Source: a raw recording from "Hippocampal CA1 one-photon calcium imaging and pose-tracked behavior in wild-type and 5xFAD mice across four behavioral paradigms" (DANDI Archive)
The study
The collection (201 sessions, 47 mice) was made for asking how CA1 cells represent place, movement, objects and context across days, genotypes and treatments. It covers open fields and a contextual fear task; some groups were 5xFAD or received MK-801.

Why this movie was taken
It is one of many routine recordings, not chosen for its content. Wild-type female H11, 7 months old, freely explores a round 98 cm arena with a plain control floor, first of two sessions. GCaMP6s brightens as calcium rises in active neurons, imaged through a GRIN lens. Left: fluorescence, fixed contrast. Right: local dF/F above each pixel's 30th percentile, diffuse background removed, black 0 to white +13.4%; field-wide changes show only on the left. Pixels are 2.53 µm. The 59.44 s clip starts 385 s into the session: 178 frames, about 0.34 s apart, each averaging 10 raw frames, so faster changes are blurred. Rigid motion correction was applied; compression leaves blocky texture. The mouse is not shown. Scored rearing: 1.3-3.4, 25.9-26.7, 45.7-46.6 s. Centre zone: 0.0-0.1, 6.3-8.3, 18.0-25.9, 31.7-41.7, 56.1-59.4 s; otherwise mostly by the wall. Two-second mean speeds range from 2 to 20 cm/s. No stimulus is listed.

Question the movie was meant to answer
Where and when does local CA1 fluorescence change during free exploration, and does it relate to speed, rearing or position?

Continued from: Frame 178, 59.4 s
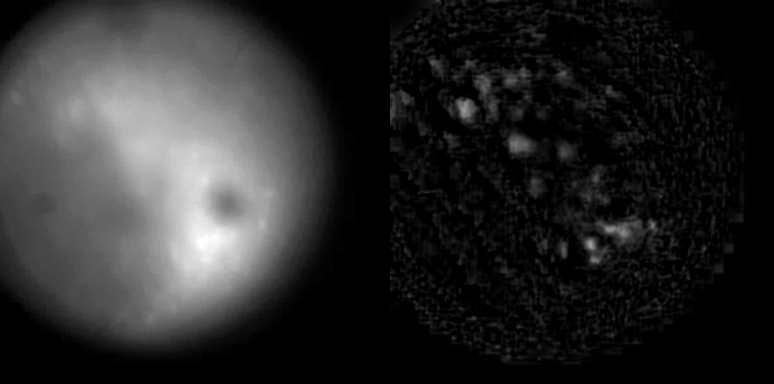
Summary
CA1 pyramidal neurons combine CA3 and entorhinal input while interneurons keep firing sparse. Spikes admit calcium, which GCaMP6s reports with a fast rise and a decay of a second or more. Through the minute, a few compact sources were active at a time, mostly along the bright oblique band, and their membership kept changing. The central group faded by about 1.7 s, then the same site fired again near 5 s and at 12.8 s. Upper, far-edge and lowest cells were strong by 9.4 s, and at least five upper sites switched on together at 17.1-18.1 s. Sources beside the dark patch switched on at 27.9-28.9 s, band cells jumped almost together by 40.6 s, and the upper group peaked at 47.4-47.7 s. Mid-band activity followed from 48.7 s, and tissue below the patch brightened at the end. Many onsets took under a second and decays took seconds, as bursts followed by calcium clearance would produce; longer rises suggest repeated firing. Separately, a glow shared by active and quiet tissue rose at rears and at other times, and sank by about 12% while the mouse sat nearly still around 10-18 s.

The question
Partly. The movie shows where and when local fluorescence changes: compare the band foci at 0.0 s, the upper and lowest cells at 9.4 s, the sources beside the patch at 28.9 s, the upper group at 48.0 s and the tissue below the patch at 59.4 s. Rearing: the shared glow stepped up by about 2-6% at all three rear onsets and fell as each ended, more than random placements of the same bouts gave. It also rose without a rear (34.9-36.9 s, 51.4-52.4 s), and in other mice the link was inconsistent. Local onsets around rears were staggered, so no rear-locked ensemble is shown. Speed: in two-second bins, less tissue was locally active when the mouse moved faster (rank correlation about -0.56). This is one minute from one mouse; her second session leaned the same way, but four other mice leaned the other way. The shared glow did not follow speed reliably: it was low at 10-18 s but ordinary at 4-6 s, although both were slow. Position: local activity did not differ clearly between centre and wall, different cells were active on each centre visit, and so few visits cannot test place tuning. Apparent activity over the dark patch at 11-18 s and along its border around 54 s reflects the shared glow falling, not firing.

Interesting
1. The narrow source outward of the dark patch stayed recognisable from about 28.5 s until it weakened near 57 s, though it dimmed in between, while most sources lasted seconds. It could be a repeatedly firing pyramidal cell, an interneuron (the CAG promoter does not select cell type) or a vessel-edge effect. Persistence: fairly sure; identity: unsure. Test with full-session source extraction, two-photon imaging and interneuron labelling.

2. Neighbouring upper cells changed in opposite directions (6.0-9.4 s and 53.4-56.1 s). This could reflect separate inputs or local inhibition. Moderately sure of the opposition, unsure of the cause. Test whether nearby pairs are anticorrelated beyond shuffled controls after neuropil correction, then silence interneurons.

3. The shared glow stepped up at each rear onset and fell at its end, even in tissue without active cells. It could reflect widespread neuropil activity, blood-volume change or altered light collection with head posture. Sure it recurs in this clip, unsure of the cause and of its link to rearing with only three bouts. Test across full sessions with a head accelerometer, a calcium-independent reference channel and simultaneous field potentials.

